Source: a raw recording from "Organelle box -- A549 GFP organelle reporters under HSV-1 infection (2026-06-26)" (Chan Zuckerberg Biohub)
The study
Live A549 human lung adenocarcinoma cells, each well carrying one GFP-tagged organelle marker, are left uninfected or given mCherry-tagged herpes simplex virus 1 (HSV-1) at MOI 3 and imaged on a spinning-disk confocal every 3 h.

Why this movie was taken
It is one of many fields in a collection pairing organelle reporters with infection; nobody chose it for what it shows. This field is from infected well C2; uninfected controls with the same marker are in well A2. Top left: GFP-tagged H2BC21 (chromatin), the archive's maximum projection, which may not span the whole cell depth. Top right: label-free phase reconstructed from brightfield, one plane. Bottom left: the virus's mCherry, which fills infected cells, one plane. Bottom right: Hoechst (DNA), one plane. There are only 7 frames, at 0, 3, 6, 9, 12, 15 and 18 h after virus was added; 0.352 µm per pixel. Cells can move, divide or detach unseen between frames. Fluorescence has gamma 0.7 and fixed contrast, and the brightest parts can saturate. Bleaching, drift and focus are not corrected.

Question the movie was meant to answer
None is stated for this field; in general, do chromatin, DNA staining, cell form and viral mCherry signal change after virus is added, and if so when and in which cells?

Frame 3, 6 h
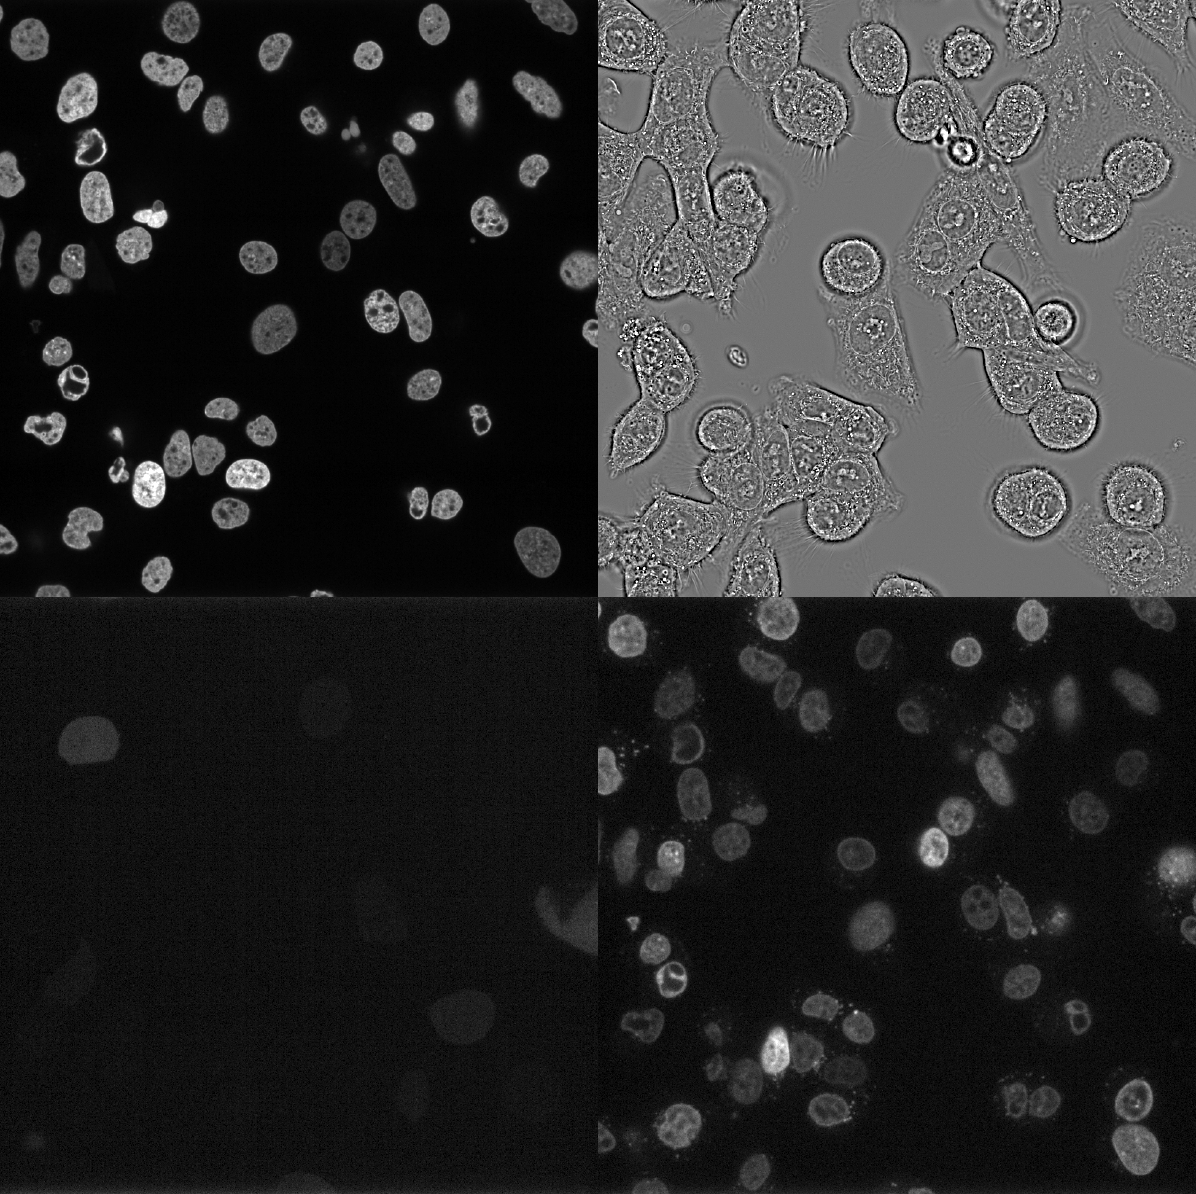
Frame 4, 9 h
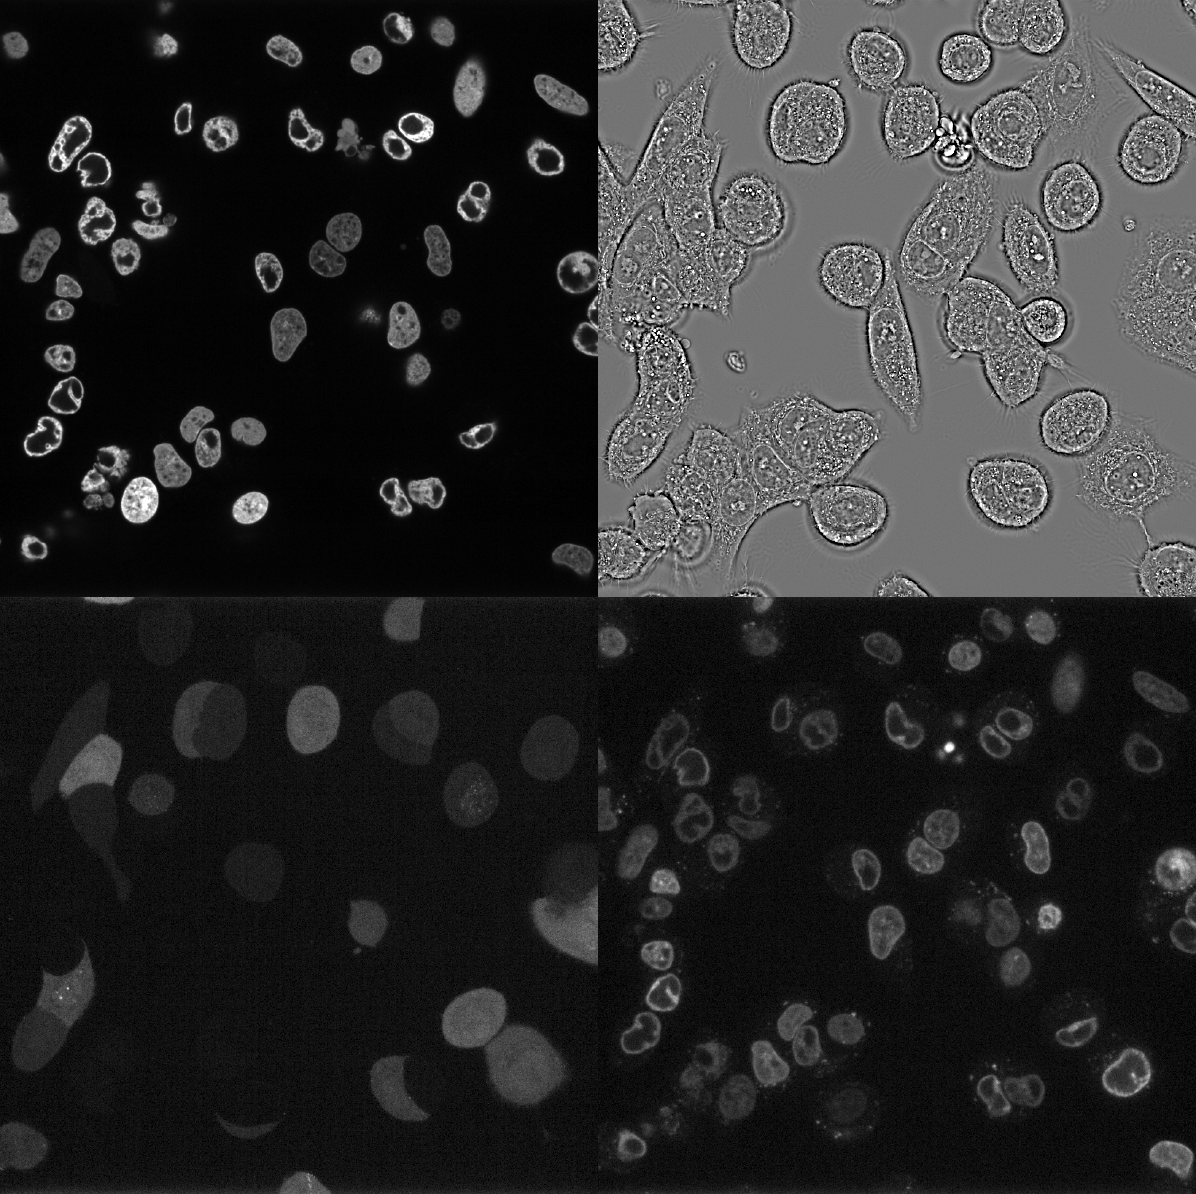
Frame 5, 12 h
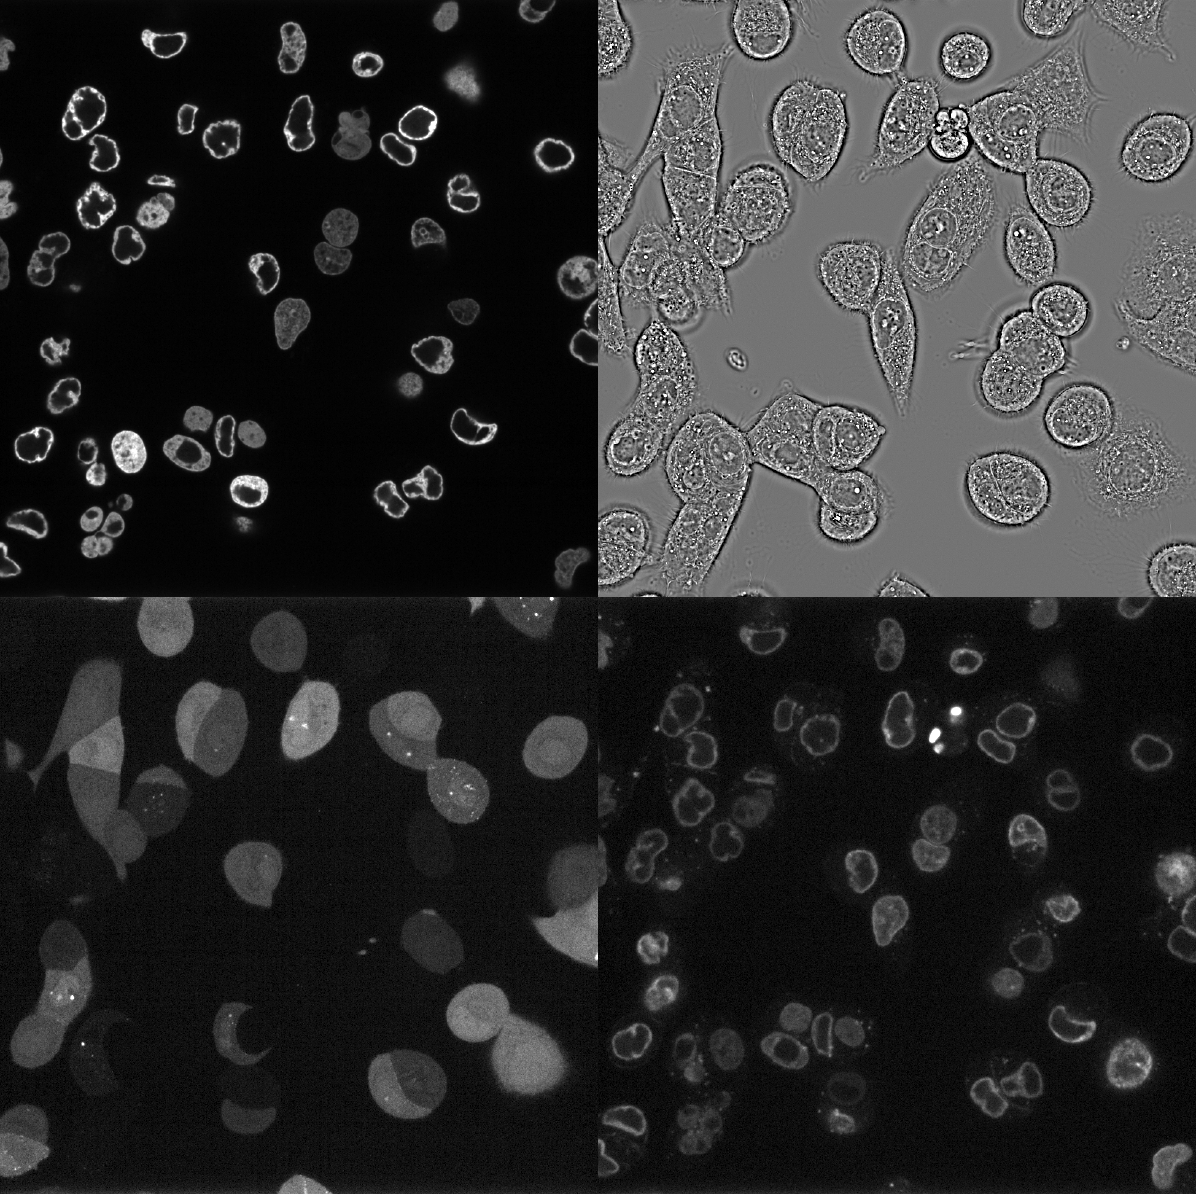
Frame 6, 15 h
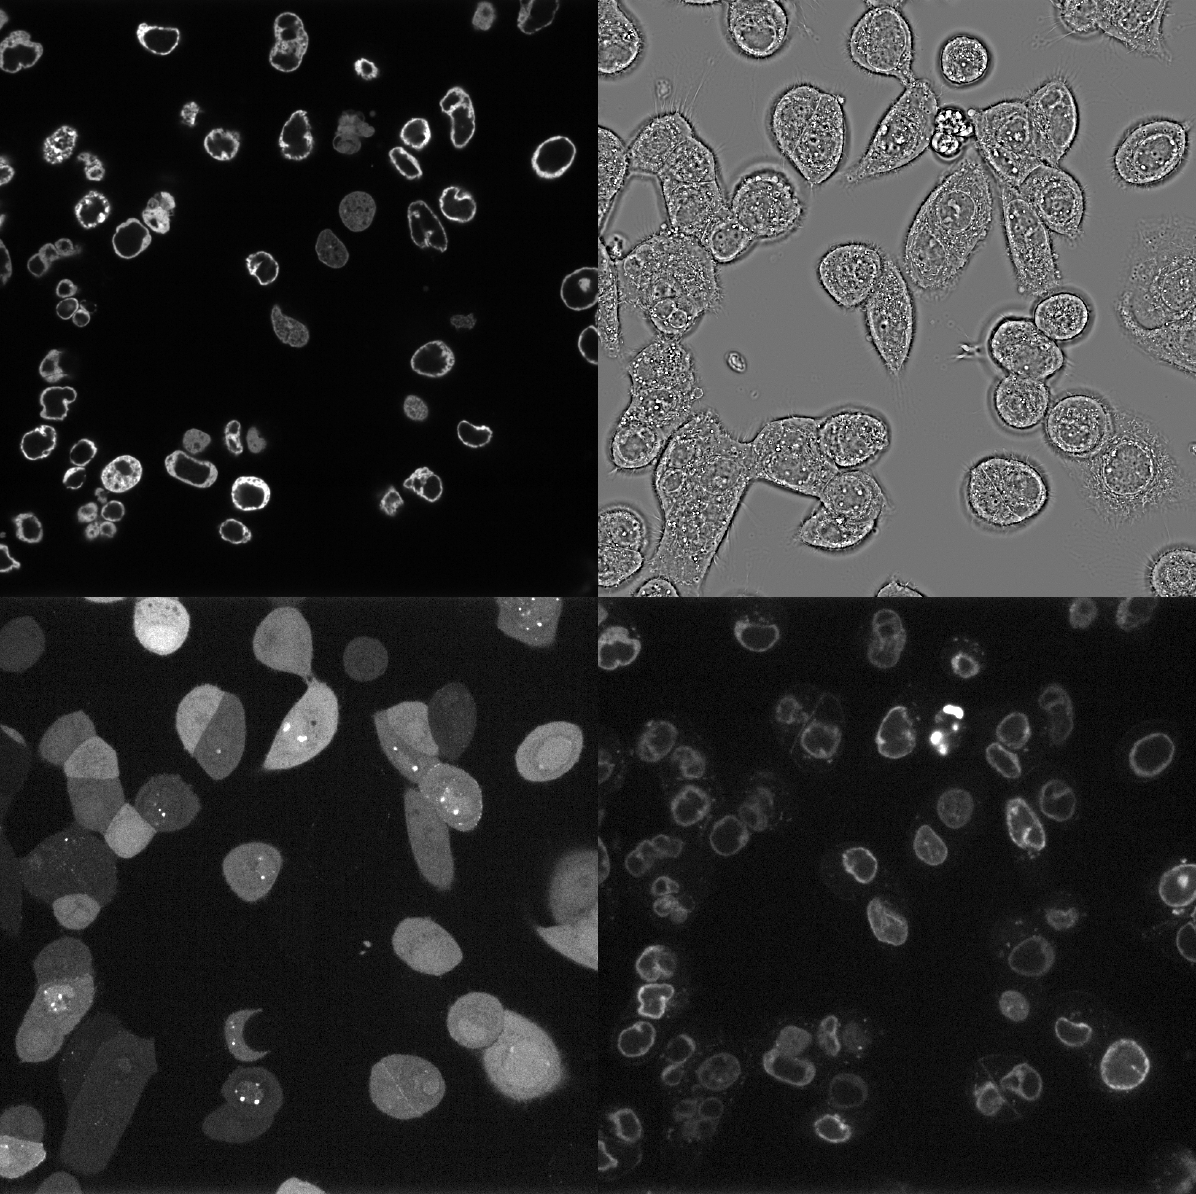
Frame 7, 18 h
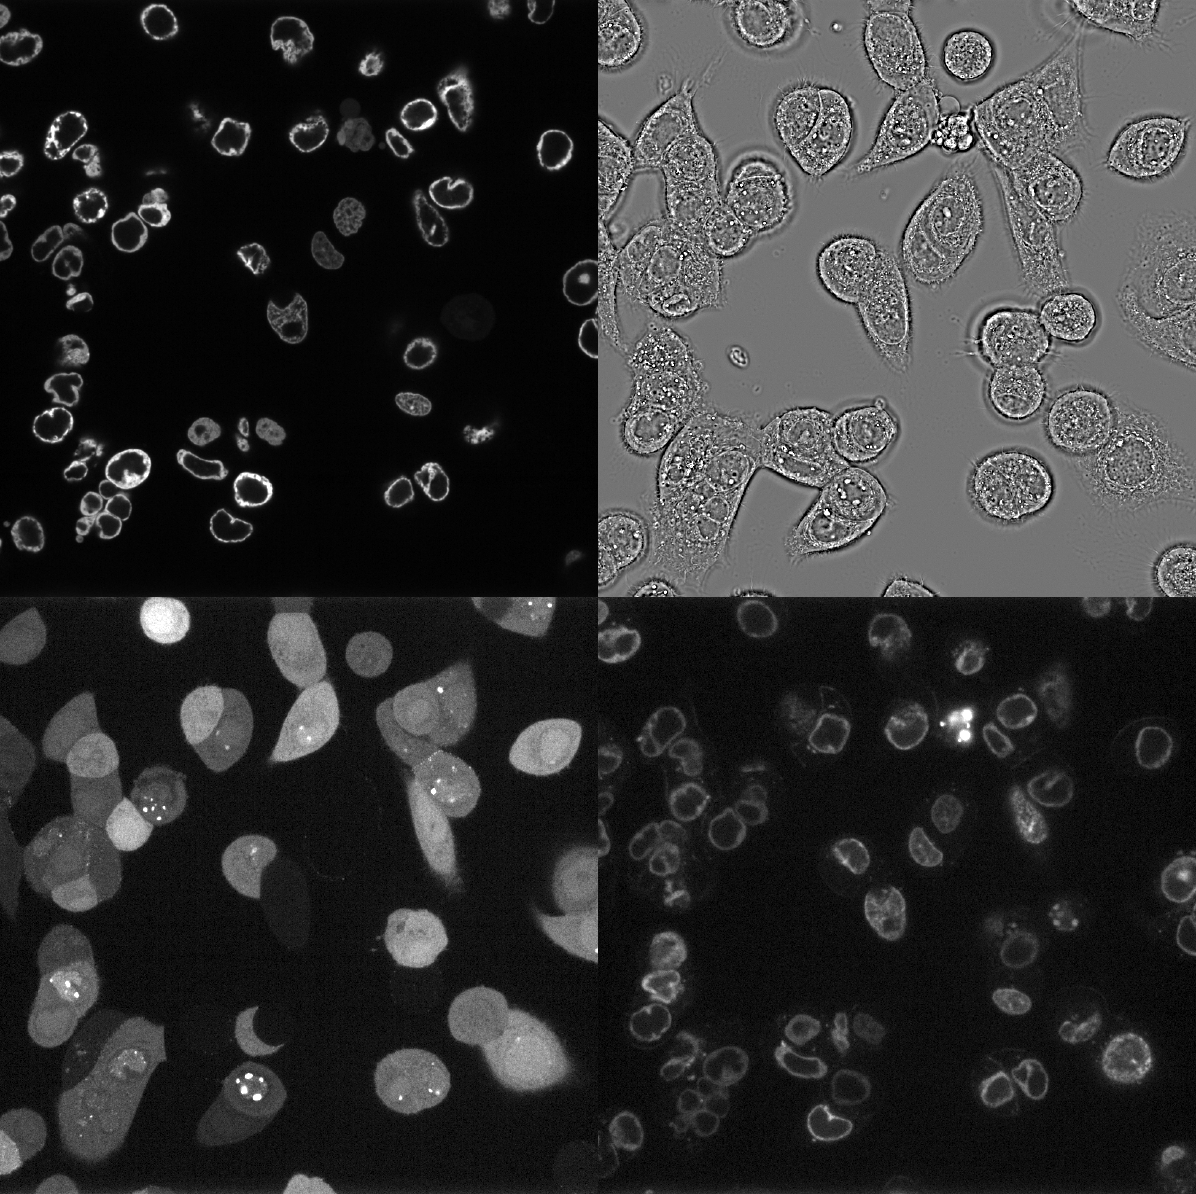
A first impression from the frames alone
An infected cell appears to cup a rounded cell that stays mCherry-negative with textured chromatin. Seen: an mCherry-positive crescent partly surrounds a rounded mCherry-negative cell at 12, 15 and 18 h. The inner cell keeps textured H2B, and a small deformed nucleus lies beside it. The same arrangement at three time points makes a chance overlap in one frame less likely. Known: entosis and other cell-in-cell structures occur in epithelial tumour cells, favour rounded or detached inner cells, and squash the host nucleus into a crescent. Inference: widespread infection-induced rounding could promote cell-in-cell invasion, and the inner cell might be shielded from virus or simply late. Overlap of a flat cell on a round one is the main alternative.

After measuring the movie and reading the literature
Herpes-infected cell curls around a still-dark neighbour
In HSV-1 infected lung cancer cells, a glowing infected cell curves about halfway round a neighbour with little or no virus signal; this looks more like two cells rounding up together at different stages of infection than one swallowing the other, but no test here settles it.

What could not be tested comes first. There is no mCherry z-stack, membrane label or tension measure, and uninfected cells have no cytoplasmic label, so neither engulfment nor dependence on virus can be decided here.

The crescent is real. In C2_9 an infected A549 cell, mCherry-positive from 12 h, curves round a neighbour still near background at 18 h. It faces 200, 228 and 190 degrees of it. The inner cell's chromatin stays textured; the crescent cell's is marginated and its nucleus breaks up. The two crescent edges are equally sharp, so in this single slice it is a side-by-side boundary; overlap above or below is possible.

The first description merged two pairs. The 9 h crescent lies lower down, and its inner cell is positive by 15 h. At 18 h the main inner cell reads much like an uncupped dark neighbour (20.6 and 19.7).

Similar arcs surround 12 distinct dark cells across all four infected fields, about 8 of them facing mainly one bright cell. By 18 h 10 of the 12 are mCherry-positive or visibly grey, one borderline and one judged by eye. Over the next 3 h, 8 of 12 cupped cell-intervals turned positive against 13 of 38 with little contact (p=0.09). This gives no support to shielding; if anything the trend is opposite, though location and light spill confound it.

The best explanation, at about 65%, is that two neighbours round up together and the later-infected one bulges into the earlier one. The main pair were neighbours before, share one outline and do not progress. One of 12 cups flattens and then reverses (B2_1). Mechanical differences are inferred. A curvature survey gave the opposite sign overall; it was contaminated by halos and is set aside, but it leaves no general rule that dim cells bulge into bright ones.

One of 12 resists this reading. In C2_10 a dark cell goes from 160 to 276, 256 and 344 degrees between 9 and 18 h. Stricter thresholds give 288-300 degrees and its outer wall is thin and dim, so closure is near-complete in plane at most. Its chromatin stays textured. This is the best candidate for real engulfment.

Entosis by rounding or contractility is known (PMC7563411, PMC11059358, PMC5505699), and EBV in-cell infection is cited in a review. What remains new is a description in HSV-1 infected A549 cells, not a mechanism. Raw 3D phase and a membrane dye on cells like the C2_10 one would decide.

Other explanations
1. Early, arrested or true engulfment (entosis-like). About 20% for the set; best case the C2_10 cell, low for the main pair. For: round inner cell with textured chromatin, deformed outer nucleus, C2_10 344 degrees at 18 h. Against: main pair never closes; no visible entotic vacuole; 1 of 12 closes in plane. At stricter thresholds (60 and 90) the C2_10 18 h arc is 300 and 288 degrees, and the wall on the open side is dim and thin (peaks 35-60 over background 17 at 170-220 degrees), so closure may be a thin rim or blur. Nuclear deformation is weak evidence because infection deforms nuclei throughout the field.
2. Flat cell over or under a round one. About 10%. mCherry is one slice and GFP a maximum projection. Equally sharp edges and a medium-level pocket at 12 h argue against it in that plane; contact above or below is not excluded.
3. Shrinking, dying crescent cell squeezed by its neighbour: plausible contributor in the main pair (area falls 196 to 160 µm2, nucleus breaks up); compatible with the best explanation.
4. Chance. 18 dark nucleus-frames had arcs of at least 150 degrees vs 3.4 mean, 8 maximum for random dark placement. Three are one fragmented body, leaving 15; several hits are packed islands, frames are not independent, and the null ignores clustering, so the excess shows contact, not engulfment.
5. Shielding from virus: not supported. In the next 3 h, 8 of 12 cupped cell-intervals turned positive vs 13 of 38 with arcs below 60 degrees and 11 of 28 in between (Fisher cup vs low arc p=0.09; 42 unlinked nuclei lost). Cupped cells trend towards converting more, confounded by location and light spill.

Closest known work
Nearest opened: PMC7563411 (passages), entosis review. Same: adherent tumour cells, crescent outer nucleus, intact inner cell. Differs: full enclosure and an entotic vacuole are required and not seen here; no infection in the passages read.
PMC11059358 (passages): more contractile, stiffer cells enter less contractile ones. Same: a mechanical mismatch could curve the contact. Differs: mechanics unmeasured here.
PMC5505699 (passages): de-adhesion and rounding permit entosis in adherent epithelium, partial and complete forms. Differs: mitotic cells, no virus.
PMC8534218 (passages): review citing EBV 'in-cell infection' of epithelial cells through cell-in-cell structures with B cells (Ni 2015, not opened). Differs: two cell types and a transmission route; here the outer cell is the visibly infected one.
PMC9257086 (not opened, search result): infected cells squeezed out by uninfected neighbours in bacterial infection.
Left as new: only the description that HSV-1 infected A549 cells form such cups around later-infected neighbours. Searches found no HSV-1 report, within open PubMed Central titles and abstracts.

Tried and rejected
Automated contact-curvature survey (14 crashed). As measured it went against 'dimmer cells bulge into brighter ones': 73 vs 391 contacts beyond 0.1 in a check, 85 vs 263 beyond 0.05 in a check, i.e. brighter cells bulging. A check overlays show many halo segments around single bright cells, so I judge the sign biased and do not use it, but no general direction rule is supported, and several bright cells do bulge into dim ones by eye.
Ray arc failed on the third pair at 12 h (0 degrees at threshold 40, 38 at 25) because the crescent is dim; described by eye only.
Empty-area control: 0 degrees.
Uninfected crescent count: not possible without a cytoplasmic label.
Census missed C2_10 at 12 and 18 h because of its darkness cut-off and nucleus splitting, so counts are approximate.
Projection and display: GFP is a maximum projection, so nuclear overlap in depth is hidden; the mCherry crescent is not a projection but one slice. Gamma and fixed contrast do not create the shape; saturation and spill near bright cells can raise dark-cell levels. Sampling every 3 h hides how cups form.

